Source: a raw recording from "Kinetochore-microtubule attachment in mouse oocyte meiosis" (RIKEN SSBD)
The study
The authors ask how attachments between kinetochores and microtubules are regulated in meiosis I, and how kinases, phosphatases and the stretching of bivalents (paired homologous chromosomes) relate to this.

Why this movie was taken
It is one of a set of oocytes filmed to follow the phosphatase PP2A-B56 over time. The oocyte expresses 3mEGFP-PP2A-B56ε (green; identity from the folder name). Magenta is not named; it marks chromosomes or kinetochores. The set mixes oocytes with and without monastrol, a kinesin-5 inhibitor that blocks bipolar spindle formation; which this oocyte had is not recorded, although the file name includes "monastrol". Left: confocal fluorescence, a maximum projection of 25 planes 1 µm apart, so depth is lost. Right: transmitted light, middle plane only. Each panel is 30 µm wide. There are 45 frames about 15.1 min apart, 0 to 662.7 min; 11 are missing and black. The stage at time 0 is not recorded. Whole-field jumps are probably re-centring. Images are smoothed (gamma 0.8), with contrast fixed per channel for this movie, so a weak channel may show mostly background; bleaching is uncorrected. The recording was not chosen for what it shows.

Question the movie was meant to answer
Where is the PP2A-B56ε signal relative to the magenta structures, and does its location or brightness change over time?

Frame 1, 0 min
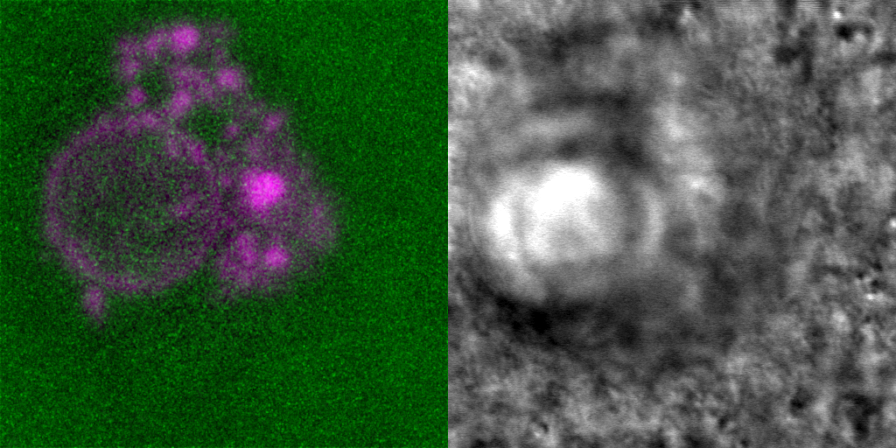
This is a mouse oocyte whose chromosomes still look as they do in prophase I, before a spindle forms. The magenta marker, probably chromatin, surrounds a sphere about 12 µm across that matches the smooth, round body in transmitted light, most likely the nucleolus. Beside it lie diffuse chromatin and compact foci, probably clustered pericentromeric heterochromatin; no separate bivalents can be made out. PP2A-B56ε is reduced across a nucleus-sized zone that reaches beyond the chromatin, so the unlabelled envelope is probably still closed and the oocyte at the germinal vesicle stage.

As meiosis I resumes, oocytes normally dismantle the nucleus, condense their bivalents and build a spindle from many microtubule-organizing centres. Kinesin-5 pushes the poles apart, and homologous kinetochores pulled in opposite directions stretch each bivalent. In other work, Aurora kinases destabilize kinetochore–microtubule attachments, while PP2A-B56 opposes that phosphorylation (PMC7072534). Monastrol, if present here, would prevent bipolarity and so reduce this stretching, testing whether phosphatase recruitment depends on it.

For now, PP2A-B56ε fills the cytoplasm and falls to roughly half that level in the nucleoplasm beside the nucleolus, with no distinct enrichment at the foci. Some of this residual signal could come from cytoplasm above or below, because depth is projected. Kinetochore recruitment is therefore not detectable at this starting point.

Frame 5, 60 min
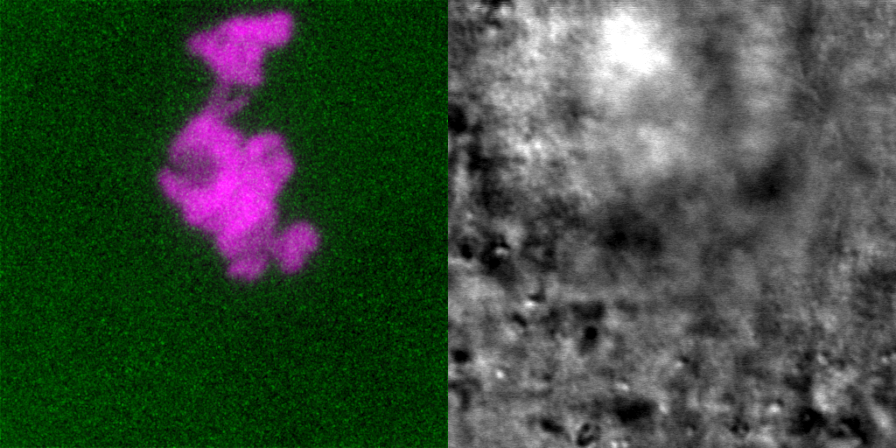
The oocyte has resumed meiosis: its nucleus breaks down and its chromatin condenses. A smooth nuclear outline was visible in transmitted light at 15 and 30 min, and PP2A-B56ε was most clearly excluded from the nucleus at 30 min. By 45 min this has reversed: the phosphatase fills the former nuclear space, about 20–24 µm across, and is brighter there than in the surrounding cytoplasm, while the nucleolus still keeps it out. The envelope therefore became permeable between 30 and 45 min. The excess probably arises because the nuclear space holds few organelles and so more soluble protein, though nuclear binding could contribute.

Until 45 min the chromatin gathers slowly into denser clumps and the nucleolus keeps its chromatin shell. By 60 min the nucleolus, its shell and the nuclear outline are gone, and the chromosomes form compact, bright clusters, with no individual bivalents resolved. CDK1 activation probably drives this, through lamina disassembly, nucleolar dispersal and condensin-mediated compaction.

By 60 min PP2A-B56ε is almost even across the field and dimmer overall, possibly through mixing, bleaching or a change in imaging depth. No kinetochore-like spots are visible, although the strong chromosome signal could mask weak ones. Spindle assembly cannot be judged because microtubules are unlabelled.

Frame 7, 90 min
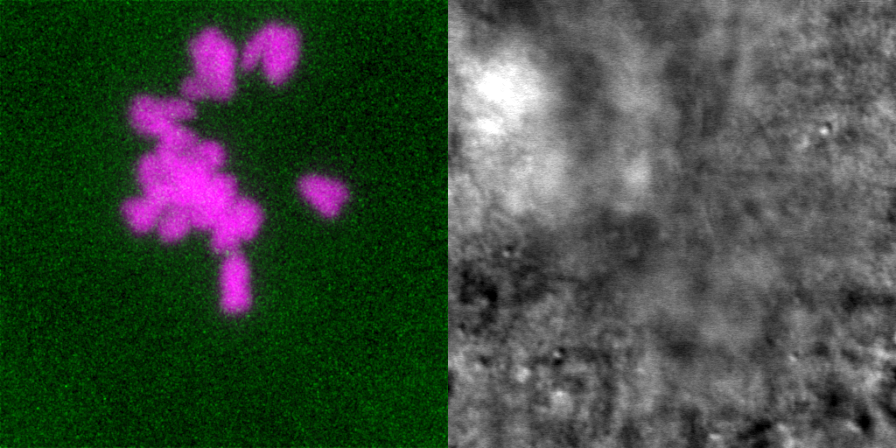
The oocyte's chromosomes continue to condense and resolve from one another. The lobed clusters of 60 min have become separate, smooth-edged bodies about 2–3 µm wide and up to 4–5 µm long around a still crowded core. Several are probably single bivalents, although projection can merge neighbours. The dim hollow in the main cluster at 60 min, perhaps the last trace of the nucleolar region, is gone. Condensin and topoisomerase II probably drive this compaction and disentangling. One body lies a few micrometres from the rest, so early microtubules may already be moving bivalents, but its path cannot be traced.

The bivalents form neither a plate nor a ring, and none shows clear stretching between poles. This is expected early in prometaphase, so it does not reveal whether monastrol is present.

PP2A-B56ε stays diffuse, perhaps slightly weaker in the space among the chromosomes. One speck stands out from the noise, at the inner end of an elongated bivalent where it meets the core. It could be a first loaded kinetochore, but a single speck does not establish recruitment, and the other bivalents show none.

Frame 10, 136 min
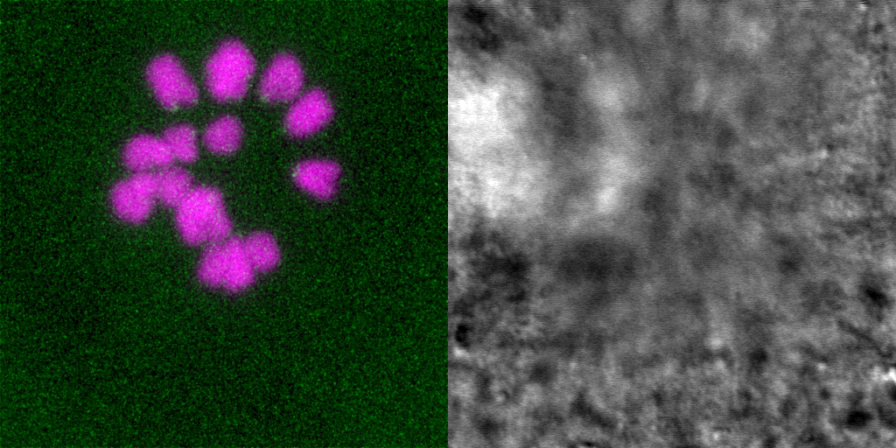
The oocyte's bivalents have moved apart into an open, incomplete ring about 15–17 µm across at its outer edges, consistent with early spindle microtubules pushing chromosomes to the surface of an unseen microtubule mass. Most of this happened by 120 min: the crowded core opened out, leaving a nearly chromosome-free centre, and by 136 min the bodies shift only slightly. About 13 are distinguishable, fewer than the mouse's 20 bivalents, so some still overlap. In other work, normal mouse oocytes form such a ring, the prometaphase belt, but a monopolar, monastrol-treated spindle can also look similar. Several bivalents lie with their long axes pointing inward and none looks stretched, which would suit a monopolar array but also early prometaphase.

PP2A-B56ε now begins to collect on the chromosomes. By 120 min, distinct though weak spots sit at the inward-facing tips of at least three bivalents, with a few others in the crowded group, and about as many are present at 136 min. The clearest, on the bivalent lying apart from the crowded group, persists between the two times. This is probably the first kinetochore recruitment, about 75–90 min after the envelope opened, although no kinetochore marker confirms it. Most of the phosphatase remains diffuse and is somewhat weaker within the ring.

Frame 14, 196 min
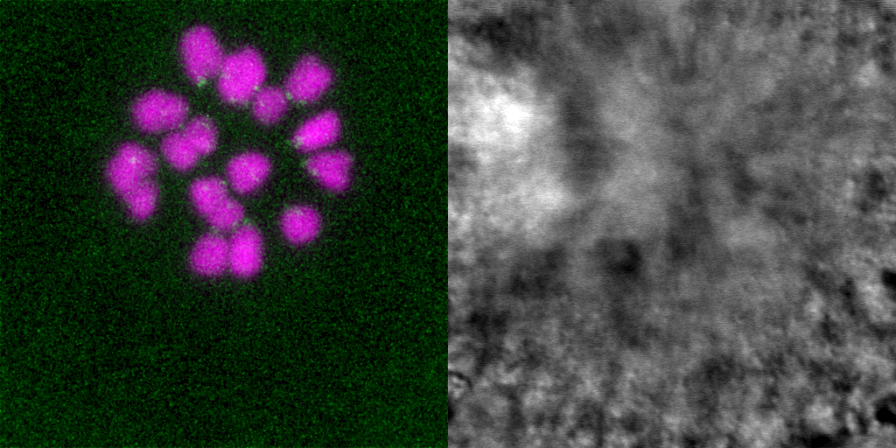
PP2A-B56ε is now probably accumulating at bivalent kinetochores. The weak spots of 136 min persist at 151 min, and by 196 min clearer spots sit on most bivalents, mainly at their inward-facing tips; their number rises from about 10 to nearly 30. They strengthen while the surrounding cytoplasmic signal dims, so noise or bleaching is an unlikely explanation. In other work, BubR1 recruits PP2A-B56 to kinetochores and the phosphatase counters Aurora phosphorylation, but mouse oocytes can stabilize attachments without kinetochore-bound BubR1 (PMC7072534), so what this pool does here is open. A kinetochore marker would be needed to confirm the position.

The bivalents change little by 151 min. After a gap in the recording, they form a more even rosette of about 16–17 distinguishable bodies, with one now near the centre in projection, perhaps lying above or below it. Inward-pointing tips suggest kinetochores facing a central microtubule mass. Compact bivalents with no visible stretching or plate increasingly fit a monopolar, monastrol-treated spindle, but a prometaphase belt remains possible. If the spindle is monopolar, this recruitment is occurring without bipolar stretching.

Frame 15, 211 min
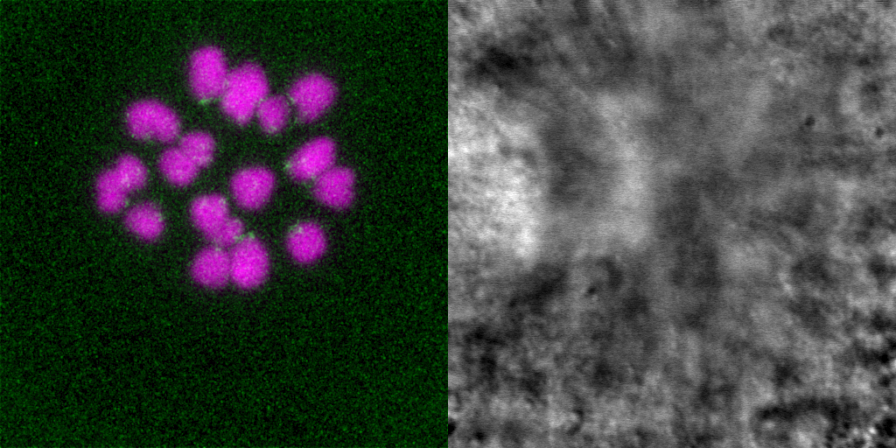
The bivalents hold their rosette, and PP2A-B56ε stays at what are probably their kinetochores. Its spots persist at the same inward-facing tips, clearest on the outermost bivalent and on one across the ring. They are now also more distinct where the lower bivalents meet and on the inner edges of two others, one of which showed little at 196 min. The same bivalents keep their spots while the surrounding signal barely changes, which supports stable recruitment, although spots this faint do not prove a rise in amount per kinetochore.

One bivalent has separated from its neighbours at the edge, and its PP2A-B56ε signal lies on the inward side. About 18 bodies are now distinguishable, closer to the expected 20 bivalents. Microtubules probably move individual bivalents while the overall arrangement holds. None is stretched or aligned on a plate, so a monopolar, monastrol-treated spindle remains plausible, but 15 minutes cannot exclude slow prometaphase.

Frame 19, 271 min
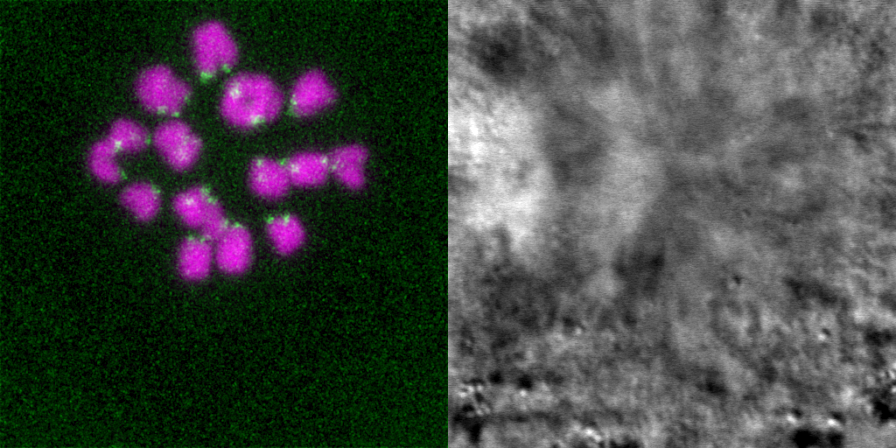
The oocyte's kinetochores are probably loading more PP2A-B56ε. Its spots strengthen gradually, and by 271 min almost every bivalent carries them, although the cytoplasmic signal does not rise. This now supports a real increase per kinetochore, which 211 min alone could not show, although movement in depth may affect individual spots.

Several bivalents, including the outermost one and the isolated one across the rosette, now show two spots side by side at the inward end, with none at the outer end. If these mark the two homologues' kinetochores, both face a common centre, as expected on a monopolar spindle; they could instead be sister kinetochores. Faint radial streaks in transmitted light would suit a central aster, but are weak evidence.

The rosette persists for another hour, with neighbours shifting and overlapping but no plate or clear stretching. Monastrol is therefore more likely, and recruitment apparently proceeds without bipolar stretching. Time since nuclear breakdown, BubR1 binding or attachment state could drive the increase; the movie cannot separate them.

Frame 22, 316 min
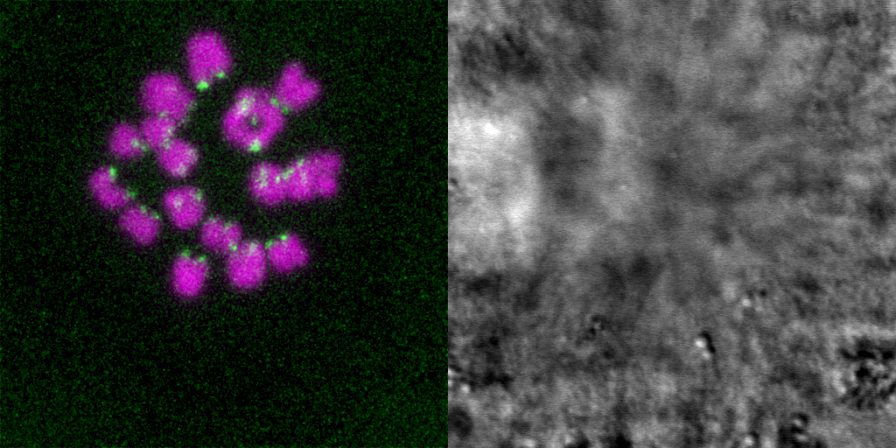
The oocyte's bivalents hold their rosette, and PP2A-B56ε stays concentrated at what are probably their kinetochores. The paired spots persist at the same inward ends and look slightly sharper on the outermost bivalent and one at the opposite flank, while the cytoplasmic signal dims. This suggests continued retention with a modest further gain, slower than the rise up to 271 min.

One large body now shows a ring with a central gap, faint at 271 min and progressively clearer. It is probably a ring bivalent, held by two crossovers and seen nearly face-on. Its two main spots lie on opposite sides, an exception to the inward pairs; its homologous kinetochores may be turned apart, although depth is lost and overlapping bivalents are possible. The gap could reflect rotation, further condensation or some tension.

Other bivalents only jostle and overlap, without a plate or clear stretching about four and a half hours after nuclear breakdown, so a monastrol-induced monopolar spindle remains the likelier reading.

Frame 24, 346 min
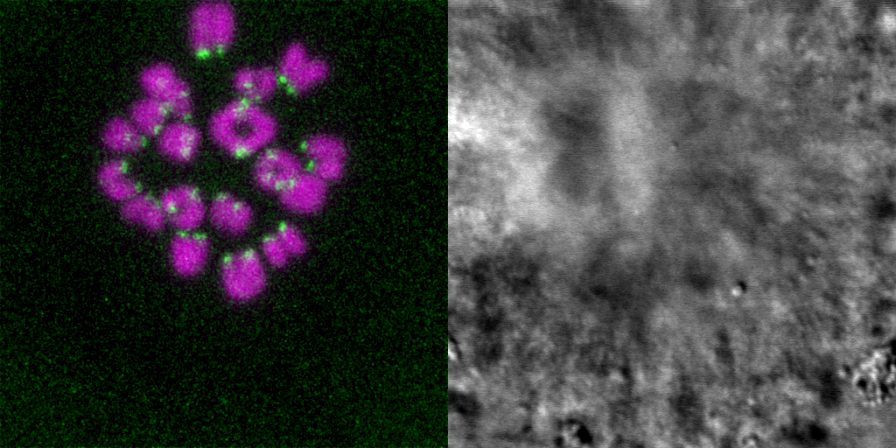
The oocyte's bivalents spread apart within the rosette while PP2A-B56ε stays at what are probably their kinetochores. About 19 bodies are now distinguishable, nearly the expected 20, because overlapping neighbours have separated. The outermost bivalent has moved roughly 2 µm farther out with its two spots still facing inward, probably through microtubule growth or chromokinesin push, though tilt in depth could contribute.

Paired spots are now easier to assign. In a two-lobed bivalent and a C-shaped one, each lobe or limb carries its own inward spot, favouring homologous kinetochores facing a common centre over sister pairs. This strengthens the monopolar, monastrol-like reading.

The ring bivalent's gap has widened, but the ring is broader across its spot axis than along it, which argues against the tension suggested earlier; its upper spot may also partly belong to an adjacent bivalent.

PP2A-B56ε spots are similar or slightly sharper over the faint cytoplasm, so binding persists without visible bipolar stretching.

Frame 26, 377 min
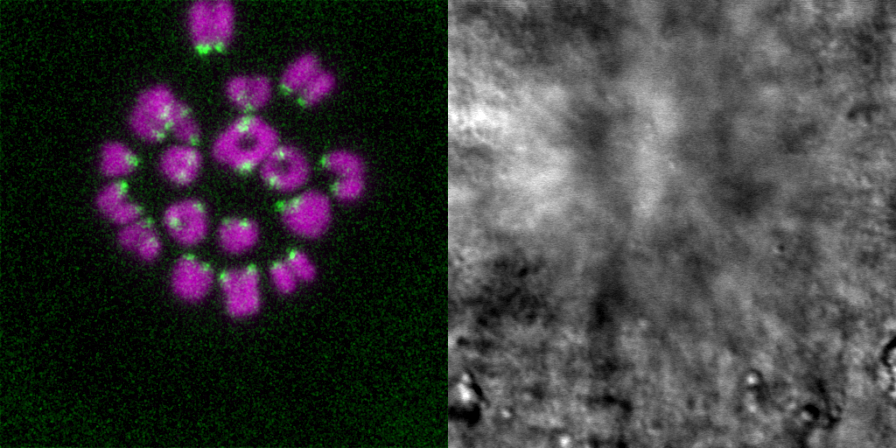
The oocyte's bivalents continue to spread outward and turn within the rosette, and PP2A-B56ε goes on building up at their probable kinetochores. The outermost bivalent lies about 1 µm farther from the ring bivalent, still with both spots inward. A large bivalent has come clear of its neighbour, so its own inward pair can now be assigned.

On the C-shaped bivalent and two others, the paired spots have moved from roughly 1–1.5 to 1.5–2 µm apart; the outermost pair has not. Rotation or splaying of the homologues could explain this, and both spots still face the centre, so it is not bipolar stretching.

The ring bivalent keeps an upper spot distinct from its neighbour's, easing the earlier doubt, and its spots are no farther apart. The adjacent bivalent now shows a similar gap and opposed spots. Both may be ring bivalents above or below a central pole, seen end-on, rather than exceptions to it.

The brighter PP2A-B56ε spots gain roughly 15% since 346 min while the cytoplasmic signal falls slightly, so recruitment is still rising more than five hours after nuclear breakdown. It does so without bipolar stretching, and monastrol-like monopolarity remains likely.

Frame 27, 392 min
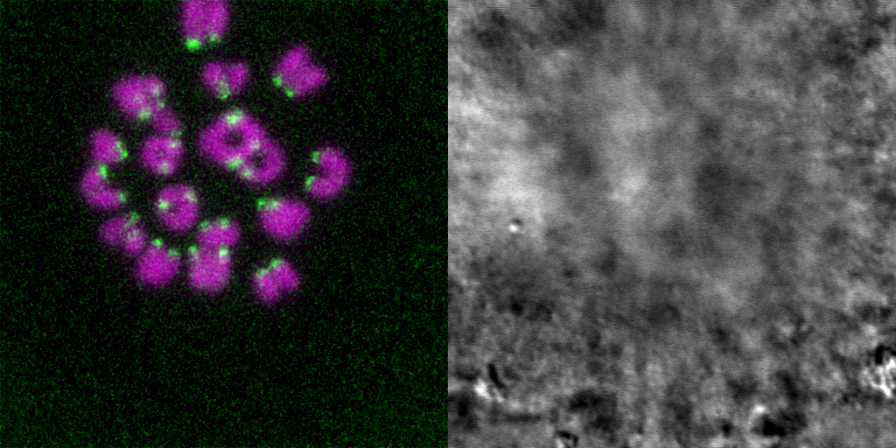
The oocyte's bivalents keep turning and shifting within the rosette, while PP2A-B56ε stays on their probable kinetochores at roughly unchanged strength. One flank bivalent opens into a second C, with a spot at the tip of each inward-facing limb, again favouring two homologues whose kinetochores face a common centre. The original C-shaped bivalent turns to face inward more squarely, and its spots lie closer together, at about 1.5 instead of 2 µm, so rotation explains at least part of its earlier widening.

Movement is not uniformly outward: the two-lobed bivalent above the ring bivalent moves about 1 µm away from it, the outermost bivalent barely moves relative to it, and two lower neighbours come to overlap. Local microtubule forces probably vary while their balance holds the rosette.

The ring bivalent and its neighbour now overlap in projection. The ring's spot pair goes from about 2.5 to 3 µm, no wider than at 346 min, and its neighbour's stays near 1.9 µm. Another inner bivalent shows a clearer central gap with unchanged spot spacing, supporting end-on viewing rather than tension. Without a plate or bipolar stretching, PP2A-B56ε retention still fits monastrol-like monopolarity.

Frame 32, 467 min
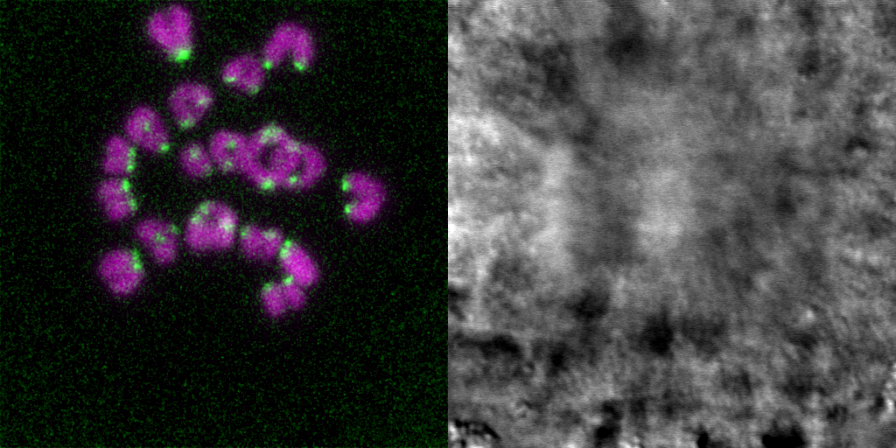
The oocyte's bivalents rearrange without forming a plate about seven hours after nuclear breakdown, and PP2A-B56ε rises slightly further on their probable kinetochores by 422 min, then levels off. In other work, untreated oocytes are usually bipolar and largely aligned by now, so a monastrol-like monopolar spindle becomes considerably more likely. Radial streaks in transmitted light at 422 min suit a central aster, but they are not clear at 467 min.

The heart-shaped bivalent at the upper edge opens steadily into a horseshoe, its spots separating from about 1.1 to 2.1 µm while both face inward. Its homologues are probably splaying or turning in view, not being stretched between two poles. The outermost bivalent's pair instead merges in projection, consistent with rotation.

Inner bivalents crowd into a chain by 422 min, which has broken up by 467 min, leaving an open space. The ring bivalent's spots move from about 2.9 µm apart at 422 min to 3.5 µm, so slight splaying or modest tension cannot be excluded there; its neighbour's stay near 2.1 µm.

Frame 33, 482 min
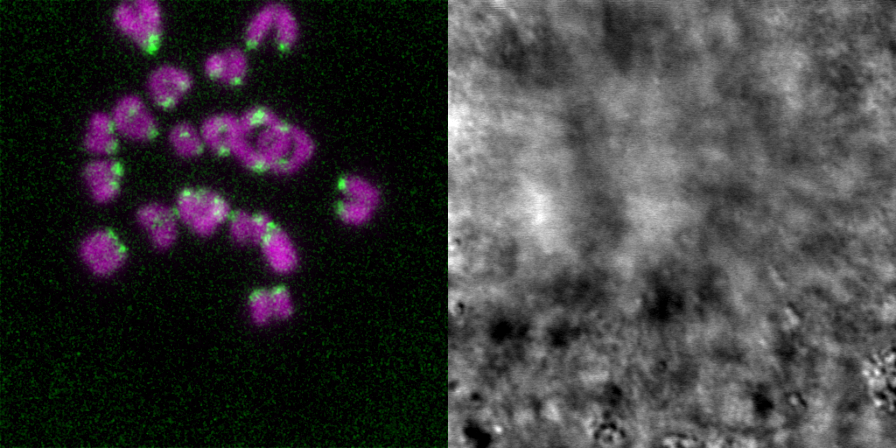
The oocyte's bivalents disperse further within the rosette while PP2A-B56ε stays on their probable kinetochores. The two-lobed bivalent at the lower end of the chain detaches from its neighbour and moves about 1.3 µm away, keeping one spot on the inward side of each lobe. The isolated C-shaped bivalent on the flank also moves about 1 µm farther from the ring bivalents, with both limbs' spots still facing inward. Outward chromokinesin push or growing microtubules could shift whole bivalents like this while both homologues remain oriented toward a common centre, which suits a monastrol-like monopolar spindle.

The ring bivalent and its neighbour hold their spot spacing at roughly 3.4 and 2.2 µm, so the slight widening by 467 min has not continued, and progressive bipolar stretching there is unlikely. The horseshoe's splay has likewise stalled.

Individual PP2A-B56ε spots brighten or dim without a common trend, probably through rotation and depth, so overall retention appears unchanged.

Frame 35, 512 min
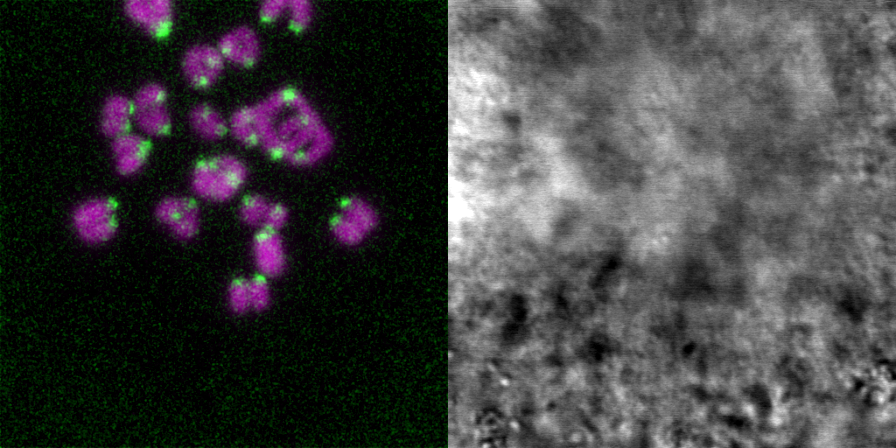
The oocyte's ring bivalent may now be coming under local tension, while the rest of the rosette shifts without forming a plate, nearly eight hours after nuclear breakdown. Its opposed PP2A-B56ε spots move apart steadily, from about 3.5 to 4 µm, and its chromatin draws to a point beneath the upper spot, as if that kinetochore leads. Rotation or crowding by the inner bivalent that abuts its flank could contribute, but the 482 min note dismissed progressive stretching here too firmly. The neighbour's spacing stays near 2.4 µm, so any pull is local rather than a general shift to bipolarity.

Most other bivalents keep inward-facing pairs. The two upper ones and the three on one flank draw together, and the two-lobed bivalent that had detached returns toward its neighbour, so the dispersal at 482 min was partly reversible.

PP2A-B56ε stays at the probable kinetochores without a common change. The ring bivalent's upper spot remains bright, so apparent stretching has not visibly reduced it.

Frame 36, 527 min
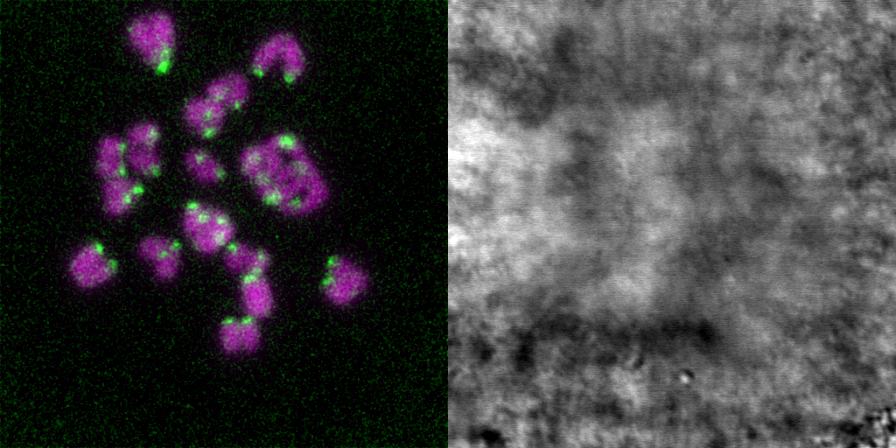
The oocyte's ring bivalent stops lengthening, which weakens the local tension proposed at 512 min. Its opposed PP2A-B56ε spots hold at about 3.9 µm or slightly closer, and the pointed chromatin beneath the upper spot is blunter. The neighbour's pair stays near 2.4 µm, and an inner bivalent now overlaps both, so crowding and turning probably contributed to the earlier shape. A brief, local pull remains possible.

Other bivalents drift individually without a plate. The flank C-shaped bivalent slips about 1 µm around the rosette with both spots still facing inward, consistent with motion around a common pole.

The large central bivalent turns to show four spots, in two pairs about 1 µm apart. These may be sister kinetochores of two homologues, or two overlapping bivalents. A flank bivalent's merged spot also resolves into two.

PP2A-B56ε remains on the probable kinetochores with no common change in brightness, and monastrol-like monopolarity remains the likelier reading.

